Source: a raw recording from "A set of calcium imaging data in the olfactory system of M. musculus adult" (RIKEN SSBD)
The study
In vivo two-photon GCaMP imaging of adult mouse olfactory sensory neurons (cell bodies and axon terminals) and mitral/tufted cells, comparing activity during nasal airflow and during odors at several dilutions.

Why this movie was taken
It is one odor recording of many, in narrow strips scanned at about 28 Hz to follow single sniff cycles. A living, tracheotomized mouse expresses GCaMP3 (brighter when calcium rises) in mitral/tufted cells; the structures are inferred to be dendrites in glomeruli. Odor: valeraldehyde 1:100 (inferred from a label), for 12 s; onset about 55 s is inferred from signal timing in sampled trials of the series, not recorded. Artificial sniffing, one cycle per 0.6 s (inferred). Both panels show the same 290 x 24 µm strip, 0.66 µm per pixel. Top: smoothed fluorescence. Bottom: dF/F against the mean of 48-53 s, 4 µm blur: black no change, red +30%, yellow +80%, white +150% or more, blue -25%, cyan -50%. Frames are 0.100 s apart, each the mean of 3 scans, covering 48.0-75.8 s of an 81 s recording. Detector offset is not subtracted; motion and bleaching are uncorrected.

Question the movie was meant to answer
Does mitral/tufted calcium signal change around the odor exposure, and if so where, when and in what direction, and is there any relation to the sniff cycle?

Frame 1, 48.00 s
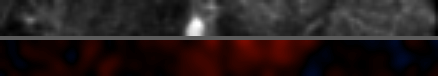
Mitral and tufted cells, the output neurons of the olfactory bulb, are being filmed where their apical dendrites probably branch into tufts inside glomeruli. Each glomerulus collects the axons of sensory neurons that share one odorant receptor. Those axons release glutamate onto the tufts, while periglomerular and other local interneurons restrain them, so an odor can excite some glomeruli and suppress others. Calcium enters the tufts through voltage-gated channels and glutamate receptors, and GCaMP3 reports it with a lag of some hundreds of milliseconds, which blunts rhythms as fast as the 0.6 s sniff. Because the mouse breathes through its trachea, the artificial sniff sets nasal airflow, which in other work can itself drive sensory neurons mechanically. Valeraldehyde, an aldehyde, should add receptor-specific input at about 55 s.

For now the network is in its pre-odor state. Fine processes crossing one side of the strip fit dendritic neuropil, and the one very bright compact body is probably a cell body or thick dendrite with high resting GCaMP3 signal, which need not mean high activity. Calcium sits modestly above baseline in the neuropil beside that body and near or slightly below it elsewhere. This could be ongoing airflow-driven or spontaneous activity, but one frame cannot separate these from noise or tissue motion.

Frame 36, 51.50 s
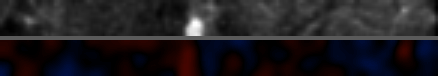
The middle tufts, the dendritic neuropil just beyond the bright body, already pulse with the artificial sniff before any odor arrives. Their calcium rises and falls by about 6% around baseline, cresting near 48.6, 49.2, 49.8, 50.4 and 51.0 s, one crest per 0.6 s sniff; the largest, at 49.8 s, reaches about +10 to +20%. Nasal airflow alone probably drives them: sensory neurons carry mechanoreceptors that air intake can activate [PMC5179112], and each puff could release a small glutamate volley onto these tufts.

The rhythm fills a patch tens of micrometres wide and the process beside the body but stops at the curved processes, which stay flat. That edge fits a single glomerulus and speaks against tissue movement, which should disturb the sharp curved processes most. The bright body changes weakly in step, so a small movement or neuropil contribution is possible there. The group at the far end is almost silent. Any odor response must exceed this standing rhythm.

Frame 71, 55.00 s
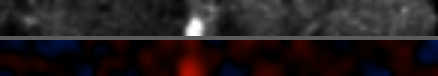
The middle tufts keep pulsing with each sniff up to the inferred odor onset, so the network enters the odor with an airflow rhythm but no lasting calcium change. Their crests near 52.2, 52.8, 53.4, 53.9 and 54.6 s reach roughly +5 to +12%, with troughs slightly below baseline between them. Such regularity fits a small glutamate volley per sniff in one glomerulus rather than irregular spontaneous bursts. The first group and the curved processes remain essentially flat.

The bright cell body or thick dendrite drifts on a slower course. Its signal dips slightly below baseline around 53.2 s, climbs unevenly, and by 55.0 s reaches about +15 to +20%, its highest value so far. At 53.8 and 54.4 s one flank rises more than the other, the pattern expected when a bright object shifts sideways; at 55.0 s both flanks rise. Calcium entry is possible, but the body is cut off by the strip's edge, and movement could simply bring more of it into view. Since the gain precedes 55 s, and transduction, synaptic transmission and GCaMP3 all add delay, this is not evidence of a valeraldehyde response.

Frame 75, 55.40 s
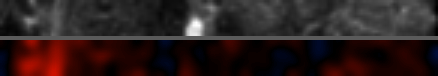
A group of mitral/tufted dendrites near the end of the strip farthest from the curved processes has probably begun to respond to valeraldehyde. Its calcium signal is at or slightly below baseline through 55.3 s, then reaches about +30% or slightly more by 55.4 s across some 30 µm. A band-like process and the bright spots beside it brighten in place, while the bright body holds its position, so sideways movement is unlikely; a local focus shift remains possible. Such an abrupt, shared rise fits tufts in one glomerulus receiving synchronous glutamate from sensory axons, perhaps on the first odor-laden inhalation, with calcium entering as the cells depolarize and fire. One frame cannot show whether it will last or follow the sniff.

The bright body falls back to near baseline, so its rise at 55.0 s now looks like a passing fluctuation or movement, not the start of a response. The neuropil beside it rises weakly at 55.1-55.3 s and also subsides, as it did before odor.

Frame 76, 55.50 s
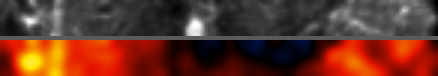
Mitral/tufted dendrites in at least two places now respond strongly, most likely to the first valeraldehyde-laden inhalation. The first group climbs within 0.1 s, its bright spot from about +20% to +90% and its band-like process from +20% to about +65%, with the surrounding neuropil at about +33%. The curved processes at the other end, near baseline at 55.4 s, reach +30 to +50%, and the short oblique process at their border rises to about +13%. The bright body between them stays in place within about 10% of baseline, which makes the focus shift considered earlier unlikely.

Two separated territories with quiet neuropil between them fit distinct glomeruli whose receptors both bind the odorant. Glutamate from their sensory axons probably drives a burst of firing that loads the tufts with calcium. In proportion to signal size, the curved processes rise together with the first group's neuropil, so the two glomeruli receive their input at about the same moment. Part of the middle neuropil dips slightly below baseline, too weakly to claim inhibition.

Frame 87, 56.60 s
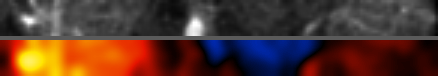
The responding tufts now pulse in step with the artificial sniff, and their responses diverge. Both groups peak near 55.7 s, ebb by 56.0 s, rise again at 56.2 s and fall by 56.6 s. This spacing of about 0.5-0.6 s fits one glutamate volley per odor-laden sniff, resolved despite GCaMP3's slowness.

The first group builds: its bright spot reaches about +145% and its band-like process +130% on the second pulse, the adjoining neuropil also strengthens, and calcium stays well above baseline between pulses, probably because it clears incompletely. The curved processes weaken, from about +50% to +30% averaged over the territory, then drop to about +10%, perhaps through sensory adaptation or growing inhibition. The short process at their border keeps most of its gain.

The middle neuropil, which pulsed with airflow before odor, instead sinks steadily to about -13% and almost loses its rhythm. The bright body still wavers by about 10% with the sniff, so movement is not absent, but movement alone would not erase the rhythm next door. Interneurons driven by the active glomeruli probably silence the airflow-driven firing there, though a slow local focus change could add to the dip.

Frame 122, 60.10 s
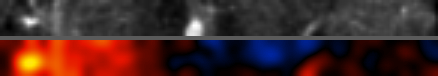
The first mitral/tufted group fires with every sniff, so the odor response becomes a steady train of bursts, not a plateau. Its calcium peaks near 56.8, 57.5, 58.0, 58.6, 59.2 and 59.8 s, and between peaks the bright spot falls only to about +75 to +100%. Peaks ease from about +135% to +115% in the bright spot and from +70% to +45% in the adjoining neuropil. The initial surge thus settles modestly; mild sensory adaptation or presynaptic inhibition is plausible, though bleaching could contribute.

The curved processes lose most of their response by 57.2 s but keep a small pulse of about +5 to +8%, cresting with or just after each burst of the first group. Their sensory input is probably still sniff-driven but weak or strongly inhibited. One short oblique process at their border holds near +20 to +25% without clear pulsing, perhaps a dendrite with separate input.

The middle neuropil stays around -10%. Its dip eases briefly at some sniffs, such as 57.6 and 58.2 s, which looks like a remnant of its airflow rhythm under inhibition. The bright body slides from about +10% to -10% between 58.7 and 59.6 s, then recovers; slow movement could explain this.

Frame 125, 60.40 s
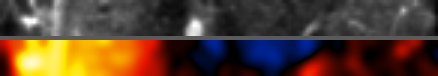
The first mitral/tufted group fires another strong, synchronous burst, so sniff-locked excitation persists about five seconds into the odor. Its calcium barely changes from 60.1 to 60.2 s, then surges: by 60.4 s the bright spot climbs from about +80% to over +130%, the band-like process from +45% to about +100%, and the adjoining neuropil from +28% to about +65%. This peak falls seven 0.6 s cycles after the 56.2 s pulse, as expected if each inhalation delivers a fresh glutamate volley. It also exceeds the two before it, so the recent easing of the peaks was partly cycle-to-cycle variation.

The whole territory rises together without moving, fitting tufts that share one glomerulus. The middle neuropil stays near -10 to -15% without following the pulse, and the bright body holds within a few percent of baseline, which argues against a global focus change and supports suppression there. The curved processes gain weakly, by about 7% overall and up to about +23% locally, as they have on earlier sniffs.

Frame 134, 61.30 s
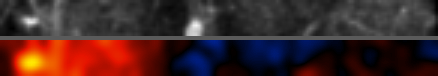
The first mitral/tufted group completes another full excitation cycle, which shows how each sniff shapes its calcium. Calcium drains after the 60.4 s peak to a trough at 60.7-60.8 s, jumps within about 0.2 s to a second peak near 61.0 s, then falls again by 61.3 s. The bright spot swings between about +80% and +130%, and the adjoining neuropil between roughly +30% and +55%. The fast rise probably reflects a synchronous glutamate volley; the slower fall, calcium clearance and GCaMP3's unbinding. Each sniff arrives before clearance finishes, which keeps a raised floor. The second peak is slightly lower, too little to call adaptation.

The curved processes show a faint rise that crests at about 61.1 s, just after the first group, matching their earlier small pulses. The border process fades from about +30% to +10% without pulsing. The middle neuropil stays suppressed, lifting only slightly around 61.1-61.2 s. The bright body now also sits slightly below baseline, perhaps through inhibition, although bleaching or a small focus change could do this.

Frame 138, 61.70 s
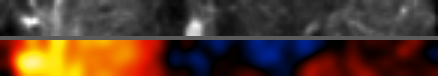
The first mitral/tufted group fires again at the sniff interval, continuing an unbroken train since the odor response began: the latest peaks, at about 60.4, 61.0 and 61.6 s, match the 0.6 s cycle. Calcium sits in its trough through 61.4 s, makes most of its climb by 61.5 s, peaks near 61.6 s and barely declines by 61.7 s. The bright spot rises from about +80% to +125%, the band-like process to about +95%, and the adjoining neuropil to about +60%. This neuropil exceeds its previous peak, so the lower second burst was probably cycle-to-cycle variation, not adaptation.

The neuropil's flank toward the bright body is still gaining at 61.7 s, perhaps because its tufts receive weaker or later input, though 0.1 s sampling makes this tentative.

The curved processes and a bright spot among them rise weakly again, up to about +18% locally and still edging up at 61.7 s, which supports a small, slightly later sniff-driven input. The middle neuropil stays suppressed without a clear pulse.

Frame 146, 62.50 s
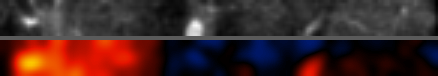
The first mitral/tufted group completes another sniff-timed burst and returns to its trough, so valeraldehyde still drives it about seven seconds into the odor. Its calcium drains from the 61.6 s peak to a low near 61.9-62.0 s, climbs most of the way back by 62.1 s, peaks around 62.2 s and falls again by 62.5 s. The bright spot reaches about +120% once more but then drops to roughly +70%, below recent troughs. Clearance may have gone slightly further this cycle; one trough does not show adaptation. The flank toward the bright body peaks with the rest at 62.2-62.3 s, giving little support to later input there.

The curved processes again rise weakly just after the burst and sink near baseline between bursts, strengthening the case for a small sniff-driven input.

The border process recovers slowly, from about +18% to +25%, without following either the bursts or the troughs, so its gain looks like slow variation in input or a slight shift of tissue. The middle neuropil stays suppressed overall but lifts to about -1% at 61.9 s, some 0.2-0.3 s after the first group's peak, perhaps a remnant of its airflow pulse.

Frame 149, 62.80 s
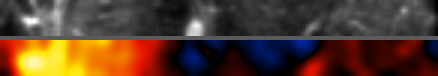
The first mitral/tufted group fires another burst on schedule, with recent peaks near 60.4, 61.0, 61.6, 62.2 and 62.8 s, so each sniff still delivers an effective glutamate volley. Calcium lies in its trough through 62.5-62.6 s, makes most of its climb by 62.7 s and edges higher by 62.8 s. The bright spot goes from about +70% to +120%, the band-like process to about +95%, and the adjoining neuropil to about +60%. Because the peak recovers fully, the lower trough at 62.5 s did not signal adaptation.

The flank toward the bright body climbs with the rest, to about +28% at 62.8 s, so its smaller signal suggests weaker input, not clearly later input.

The curved processes rise in patches at 62.7 s and more broadly at 62.8 s, up to about +17% locally, again consistent with small sniff-driven input. The border process stays near +20 to +25% through both trough and burst, as expected if it does not follow the sniff. The middle neuropil remains mostly suppressed.

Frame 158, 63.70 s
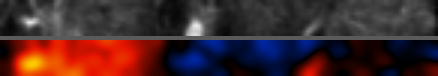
The first mitral/tufted group continues its sniff-locked train, peaking near 63.4 s, 0.6 s after the last burst, so glutamate volleys still arrive with each sniff more than eight seconds into the odor. Its calcium drains mostly by 63.0 s, lies in the trough at 63.1-63.2 s, surges by 63.4 s and returns to trough by 63.7 s. The bright spot swings between about +70% and +120%, little changed from recent cycles, so release, clearance and inhibition are close to a repeating balance. The flank toward the bright body rises with the rest.

The curved processes again gain weakly just after both peaks and sink to baseline in between, supporting their small sniff-driven input. The border process stays near +25 to +35% without a consistent sniff phase.

The middle neuropil's suppression eases to about -2% at 63.0 s, then returns to about -10%. The lift comes about 0.2 s after the first group's burst and fits the sniff phase of the pulses these tufts made before odor. Part of their airflow drive probably still breaks through the inhibition, although the next sniff brings almost no lift and slight movement could contribute.

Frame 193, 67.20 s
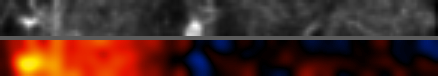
The first mitral/tufted group keeps firing with every sniff about 12 s after the inferred onset, so its sensory axons are probably still releasing glutamate on each inhalation. Peaks follow near 63.9, 64.5, 65.2, 65.8, 66.4 and 67.0 s. The bright spot's peaks run at about +105 to +117% and its troughs at about +55 to +65%, both somewhat lower than around 60 s. Mild adaptation or bleaching could explain this slow decline, but the last peak is as strong as any of the previous five, so the drive has not begun to fail.

The middle neuropil lies around -5 to -10% through most sniffs and lifts toward baseline about 0.2 s after many first-group peaks, reaching about +6% at 64.2 s. Its suppression is therefore slightly shallower, with parts of its airflow rhythm showing through. By 67.2 s it stands near or just above baseline, at one of these lifts. The border process fades from about +29% to +13%. The curved processes keep only tiny pulses of a few percent, and no odor offset is evident yet.

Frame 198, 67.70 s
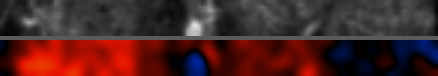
The first mitral/tufted group is losing its valeraldehyde drive, the first sign of odor offset about 12.5 s after the inferred onset. A burst was due near 67.6 s, but the bright spot instead declines, with one small hitch, from about +85% at 67.2 s to roughly +35% by 67.7 s, below its earlier troughs. The band-like process loses its lead over the adjoining neuropil, which makes only a slight rise near 67.4 s and then levels off at about +25%. Sensory axons are probably releasing much less glutamate while remaining calcium clears.

The middle neuropil does the opposite: it dips to about -6% at 67.4 s, then rises broadly to about +12% by 67.7 s, as high as its larger pulses before odor and at the same sniff phase. This fits release from inhibition, with airflow exciting these tufts again, and it makes a missed sniff an unlikely reason for the first group's failure. The bright body stays in place, slightly below baseline, making sideways movement unlikely. The curved processes show no clear response.

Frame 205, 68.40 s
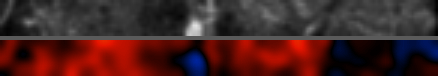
The first mitral/tufted group loses most of its valeraldehyde drive, strengthening the case for odor offset. Its bright spot decays without a clear pulse, from about +35% to +20% by 67.9 s and about +10% by 68.4 s. The adjoining neuropil still manages a weak pulse, peaking near +38% at about 68.0 s before draining to roughly +20%. Residual odor or airflow probably drives it; in other work small transients after odor were put down to odorant not yet cleared from the nose [PMC6597857]. This pulse falls about 0.2 s earlier in the sniff cycle than the odor bursts did. The bright spot's faster loss suggests a dendrite with its own input or quicker calcium clearance, perhaps even one from a different glomerulus.

The middle neuropil has resumed its airflow rhythm: it crests near 67.8 s, falls to about +5% at 68.0 s, then climbs to about +20% by 68.4 s, higher than before odor. Airflow-driven firing with a rebound after inhibition would fit. Its alternation with the first group arises because the first group's pulse has moved earlier, while the middle tufts keep their old phase. The bright body stays below baseline, and the curved processes show no clear response.

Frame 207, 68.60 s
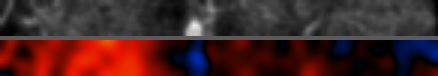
The two neuropil territories alternate with the sniff after the odor has probably ended. The tufts beside the first group's bright spot climb from about +20% to +30% by 68.6 s, 0.6 s after their 68.0 s pulse. Their sensory axons probably still release glutamate, driven by residual valeraldehyde or by airflow itself. The bright spot stays near +10% without a comparable pulse, which supports it having separate input or faster clearance.

The middle neuropil loses most of its gain, from about +20% at 68.4 s to +5%. Its dips at 67.4, 68.0 and 68.6 s are spaced one sniff apart, like its rhythm before odor, which strengthens the case for renewed airflow-driven excitation. Losing this much signal within 0.2 s is quick for GCaMP3, so sniff-linked focus change may add to it, but the neighbouring curved processes do not share the fall. The bright body holds its place, below baseline, and the curved processes remain unresponsive.

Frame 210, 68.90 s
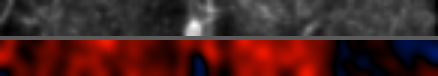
The middle neuropil fires its next sniff-timed pulse as the first group's excitation drains away, so the two territories keep alternating after probable odor offset. Calcium in the middle tufts lifts only slightly by 68.7 s, makes most of its climb by 68.8 s and reaches about +20 to +25% by 68.9 s, roughly one sniff after its last high at 68.4 s. The rise fills this neuropil but stops abruptly at the border with the curved processes, which stay at or below baseline. That edge fits tufts sharing one glomerulus, released from inhibition and probably driven by airflow, and it makes a strip-wide focus change less likely.

Meanwhile the first group's neuropil falls from about +35 to +45% to +15 to +20%, as calcium clears after its volley. The opposite phase could reflect later sensory input or inhibition between glomeruli. The bright body's deficit also eases and the process beside it gains, so some sniff-linked movement may still contribute.

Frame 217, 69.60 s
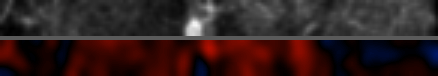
The two neuropil territories go through another alternating sniff cycle with weaker pulses, as expected if residual odor drive fades on one side and a rebound subsides on the other. The middle tufts drain from about +23% to a low near +5 to +8% at 69.2-69.4 s, then recover only to about +12% by 69.5-69.6 s, close to the size of their larger airflow pulses before odor. The first group's neuropil rises slightly to about +19% at 69.2 s, 0.6 s after its previous rise, then falls to about +7%. Its successive pulses shrink from about 68.0 s onward, so its sensory axons probably release less glutamate as odor clears, while its bright spot settles at baseline.

The bright body's deficit deepens at 69.1-69.2 s and eases by 69.4 s, roughly in step with the middle territory, so a little sniff-linked movement or shared signal is likely. It cannot be the whole rhythm: during odor the middle pulses shrank while the body's wavering did not, and the curved processes between sharp edges show no response now.

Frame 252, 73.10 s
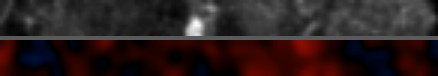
The first mitral/tufted group returns to rest, so its valeraldehyde drive has probably ended, while the middle tufts settle into their airflow rhythm. The first group's neuropil falls from about +12% at a last faint pulse near 69.8 s to +3% by 70.2 s and then stays within a few percent of baseline, while its bright spot sits slightly below. Probably sensory glutamate release has subsided and the tufts have cleared their calcium; the small deficit is too weak to claim inhibition.

The middle neuropil crests near 70.1, 70.8, 71.4, 72.0, 72.5 and 73.2 s, swinging between about -5% and +9% around a mean just above baseline. Its rebound after odor is over, and what remains is sniff-timed firing probably driven by airflow, much like that before odor.

The bright body's deficit deepens to about -15% by 72.1-72.8 s, then nearly vanishes by 73.1 s. Because one flank often gains as the body dims, slight tissue movement is likelier than inhibition. A thin process at the far end beyond the bright spot stays raised, near +20 to +25% at 71-72.5 s, then fades; its cut-off position leaves movement possible. The curved processes show no clear response.

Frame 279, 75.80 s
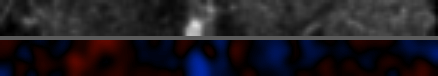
The middle tufts still pulse with the sniff well after the odor, around a baseline that is now near rest. Their calcium crests near 73.2, 73.7, 74.3, 74.9 and 75.5 s at about +5 to +10%, with troughs slightly below baseline, including 74.0 and 75.8 s. Rate, size and sniff phase nearly match those before odor, so airflow alone probably drives these tufts and valeraldehyde only interrupted them. The process beside the bright body follows the same rhythm, but the curved territory does not, which argues against movement of the whole strip; a smaller, local sniff-linked focus change remains possible.

The first group stays near rest until 75.8 s, when part of its neuropil brightens and the whole averages about +5%, at the phase of its fading pulses. It showed no clear rise at that phase at 74.0 s, so this could be spontaneous input or noise. The bright body's deficit returns and holds near -10 to -16%, which favours focus drift or bleaching over inhibition.

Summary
Mitral and tufted cells receive glutamate from sensory axons on dendritic tufts in glomeruli, and local interneurons restrain them. GCaMP3 reports the resulting calcium. Before odor the middle neuropil already pulsed weakly with each 0.6 s sniff, by about 6% around baseline. At 55.4-55.5 s two groups of dendrites became strongly excited together. The first group's bright spot reached about +145% at 56.2 s; the curved processes reached about +50%, then fell to a few percent by 57.2 s. The middle neuropil sank to about -10% and lost about half of its rhythm.

The first group fired a burst on every sniff from 55.7 to 67.0 s, twenty in all. Its bright spot's peaks eased only modestly, to about +105 to +117%. Around 67.6 s the next burst failed. The bright spot decayed to about +10% by 68.4 s, while the adjoining neuropil faded through shrinking pulses to near rest by about 70.2 s. The middle neuropil overshot to about +20% at 68.4-69.0 s, then returned to its pre-odor rhythm. The bright body never clearly responded.

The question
The movie answers it largely. Calcium changes clearly around the inferred exposure: the first group rises from 55.4 s to about 67 s, the curved processes rise mainly at 55.5-56.2 s, and the middle neuropil falls below baseline from about 55.5 s until about 67.1 s. The sniff relation is strong in the first group, whose swing covers about 50 percentage points per sniff in the bright spot. It is small but regular in the curved processes during odor, at about 3%, and present in the middle neuropil before, during and after odor at a nearly fixed phase, about 0.17 s later in the cycle than the odor bursts. Three repeat trials of the same strip show the same first-group train, the same middle suppression and the same reduced rhythm. Onset and sniff period are inferred, no airflow trace exists and no blank was examined, so absolute phase and odor specificity remain open.

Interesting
1. The middle neuropil follows the sniff without odor, is suppressed during odor, then rebounds (68.40 s). Airflow probably drives sensory neurons mechanically, and interneurons excited by neighbouring glomeruli may silence the result. I am fairly sure of the pattern, because the curved processes beside it stay flat before and after odor and lateral movement does not explain it; a local focus change could still add to it. Stopping the airflow, a calcium-insensitive marker and inhibition blockers would test this.

2. After odor the first group's residual pulses come about 0.2 s earlier in the sniff than its odor bursts, while the middle tufts keep their phase, so the two alternate. Residual odor, a different phase of airflow or altered inhibition could shift it. The shift is visible here and its cause is unknown. The bright spot meanwhile decays faster than its neighbouring neuropil, so it may have separate input or clear calcium faster. An airflow trace and tracing of the dendrite would help.

3. The curved processes respond transiently while the first group's bursts decline little. Glomeruli may differ in receptor affinity, sensory adaptation or inhibition. I am confident of the contrast, which repeats. Imaging sensory terminals in the same glomeruli, with presynaptic inhibition blocked, could separate these.

